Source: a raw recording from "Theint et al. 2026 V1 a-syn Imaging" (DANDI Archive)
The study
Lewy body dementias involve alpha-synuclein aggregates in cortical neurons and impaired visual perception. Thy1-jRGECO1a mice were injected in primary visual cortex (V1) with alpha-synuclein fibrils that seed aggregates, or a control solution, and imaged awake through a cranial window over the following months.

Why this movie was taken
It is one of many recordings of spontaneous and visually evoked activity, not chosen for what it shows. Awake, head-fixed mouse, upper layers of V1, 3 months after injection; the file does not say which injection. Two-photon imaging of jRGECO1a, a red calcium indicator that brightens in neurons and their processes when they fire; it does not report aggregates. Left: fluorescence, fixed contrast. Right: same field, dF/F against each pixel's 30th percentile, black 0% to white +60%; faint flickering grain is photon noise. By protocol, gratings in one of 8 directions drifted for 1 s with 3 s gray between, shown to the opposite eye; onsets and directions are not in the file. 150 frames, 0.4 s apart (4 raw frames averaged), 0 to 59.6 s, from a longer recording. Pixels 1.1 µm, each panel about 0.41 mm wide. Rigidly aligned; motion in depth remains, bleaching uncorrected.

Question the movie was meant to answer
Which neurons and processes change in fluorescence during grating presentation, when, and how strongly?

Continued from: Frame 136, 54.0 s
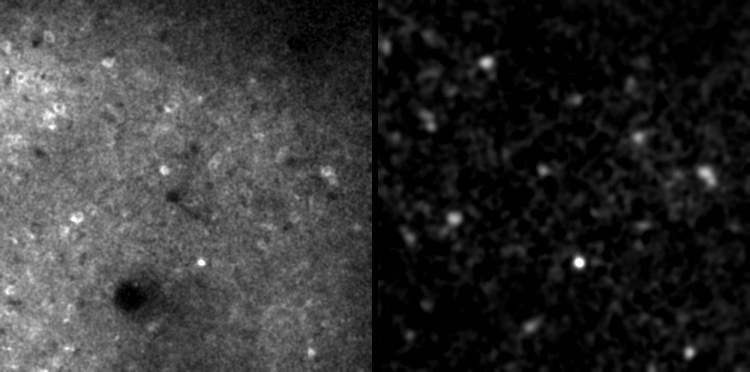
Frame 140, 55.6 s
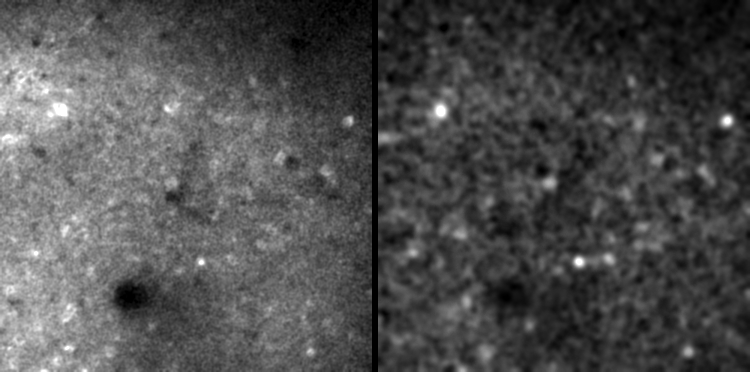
The cortical patch moves from a lull into another broad rise at 55.6 s, when neuropil brightens almost everywhere but less over the vascular patch. Apart from a weak, mostly left-sided rise at 54.4 s, it is low beforehand. The onset matches the 55.6 s predicted by continuing the 4 s cycle from 27.6 s, making grating drive likely. The rises between predicted onsets show that other drives, or movement, act as well.

A neuron beside the left cluster is weakly raised at 55.2 s and reaches the top of the dF/F range at 55.6 s, as a spike burst would produce. A far-right soma instead brightens stepwise from 54.8 s, before the predicted onset, so earlier firing or gradual entry into focus is possible.

The tiny process right of the vascular patch stays bright throughout, through both lull and rise. The tissue around it keeps the altered fine structure it took on at 52.8 s, so a held change of focus could explain this as well as sustained calcium. The near-central soma, fading at 54.0 s, is gone by 54.4 s, as indicator decay alone could produce.

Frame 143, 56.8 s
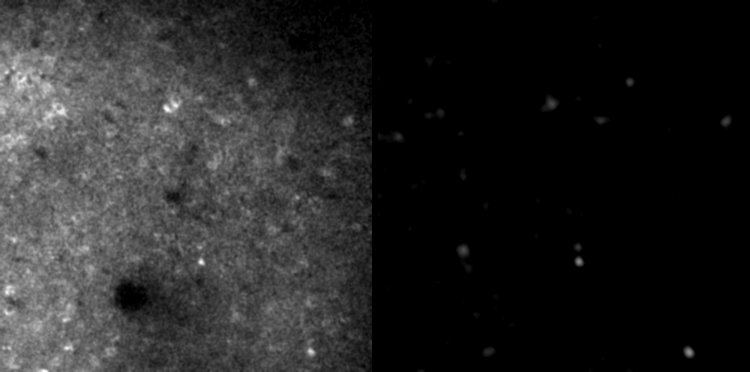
The grating-timed episode ends much as the early ones did. Neuropil climbs further to a peak at 56.0 s, about 18% above its recent level and the strongest since 4.0 s, weakens at 56.4 s and lies below baseline almost everywhere by 56.8 s. Its roughly 1 s duration fits a grating that began near 55.6 s. The final step again undershoots baseline while the cell-pair rings sharpen, so depth motion probably adds to waning shared drive.

Several neurons decay more slowly than that drop. The neuron beside the left cluster falls from its 55.6 s peak through 56.0 and 56.4 s and is a faintly raised ring at 56.8 s, as calcium clearance after a burst predicts. The far-right soma stays bright through 56.4 s and then dims in place, which makes real firing likelier than I allowed. A lower-right soma builds through 56.4 s and remains raised at 56.8 s, so it probably fired later or longer.

A left-edge soma is bright at 56.0 and 56.4 s, as it was at 4.0 and 52.4 s, so it may also be a repeat responder. A soma right of the tiny process flashes at 56.0 s. The process itself finally dims, though it stays above its surroundings. The neuron low and left of the vascular patch shows little response this time.

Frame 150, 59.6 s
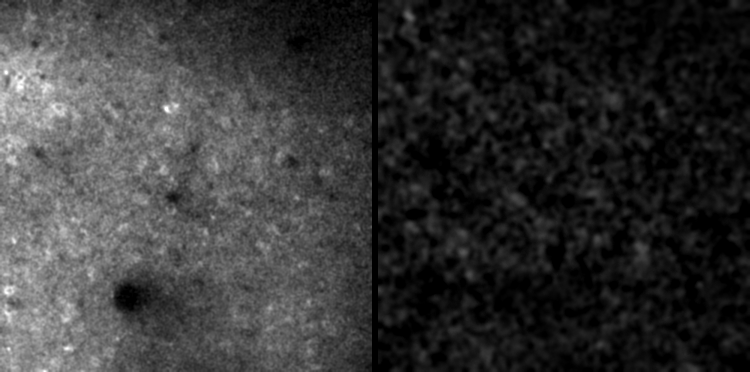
The patch ends with a weak broad neuropil rise after another deep lull. The neuropil is far below baseline at 57.2 and 57.6 s, recovers patchily at 58.4 and 58.8 s, stays raised mainly on the right at 59.2 s, and rises mildly almost everywhere at 59.6 s. That matches the onset predicted by continuing the 4 s cycle from 27.6 s, but the patchy recovery began earlier and the movie stops before a 1 s response could be confirmed. The neuron low and left of the vascular patch shows no clear rise in this last frame.

The lower-right soma dims in steps through 57.6 s and is lost by 58.4 s, while the far-right soma and tiny process fade less smoothly and are faint or gone by 58.8 s. Calcium clearance after activity probably explains the somatic falls, and a return of focus much of the process's. The soma right of the tiny process, which flashed at 56.0 s and fell back by 56.4 s, brightens again at 57.6 s and remains weakly raised through 59.2 s, outlasting the lull, so it probably fired between predicted onsets. A near-central ring peaks at 58.4 s and a soma in the upper left corner at 59.2 s, less certainly from firing.

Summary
In mouse V1, sparse excitatory neurons fire within a dense neuropil of axons and dendrites. Spikes admit calcium and brighten jRGECO1a, which then fades within a few tenths of a second as calcium is cleared.

Neuropil kept a 4.0 s rhythm throughout. It was raised on average for three frames (about 1.2 s) from 3.6, 7.6, 11.6 s and so on to 59.6 s. Rises were strongest at 0.0 to 0.4, 3.6 to 4.0 and 55.6 to 56.0 s. The rhythm explains about a third of the neuropil's variation; extra rises, as at 14.8, 18.8 and 25.6 s, came off the cycle. Lulls deepened with time, as at 45.2 and 57.2 s, partly because overall fluorescence fell about 10%.

Different neurons fired in turn. The neuron low and left of the vascular patch, the lower of two touching rings, fired repeatedly. The oval-ring neuron peaked off the cycle at 15.2 s.

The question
The movie answers this partly. Onsets are not recorded, but the rhythm has the protocol's period. A recording of this mouse facing a black screen lacks it, and other grating recordings have it. Gratings therefore probably began between 3.2 and 3.6 s and every 4 s after. Directions remain unknown.

Neuropil rose about 7% on average and up to 20%. The best single responder is the neuron low and left of the vascular patch, with clear rises in about 10 of 15 cycles (near 4, 8, 12, 16, 24, 28, 36, 40, 48 and 52 s), up to 25% above its surroundings. The soma left of centre (0.0, 8.4, 20.0, 32.0, 40.4 and 52.0 s) is also locked to the cycle, though focus may contribute. The oval-ring neuron, the soma at 5.2 s and the three at 53.6 s fired at other times, probably spontaneously.

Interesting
1. The repeat responder answered about two thirds of presumed gratings, more than a cell tuned to one of eight directions should. Its amplitude varied between cycles without following neuropil strength or focus. It may be broadly tuned, or driven partly by arousal. Confidence is high for locking and low for tuning. Direction logs and many repeats would test this.

2. The slice itself moved with the cycle: which rings were in focus changed every 4 s, here and in another grating recording of this mouse, but not with the black screen. The animal may move at each grating. Motion therefore inflates or hides some responses, although another mouse shows the neuropil rhythm with little such change. Confidence is moderate. Running records and a calcium-independent channel would separate the two.

3. The tiny process right of the vascular patch stayed bright from 52.8 to 56.4 s, just while distant tissue showed a held shift of focus. Focus is the likelier main cause, with prolonged local calcium possible. Confidence is moderate. Volumetric imaging would test it.

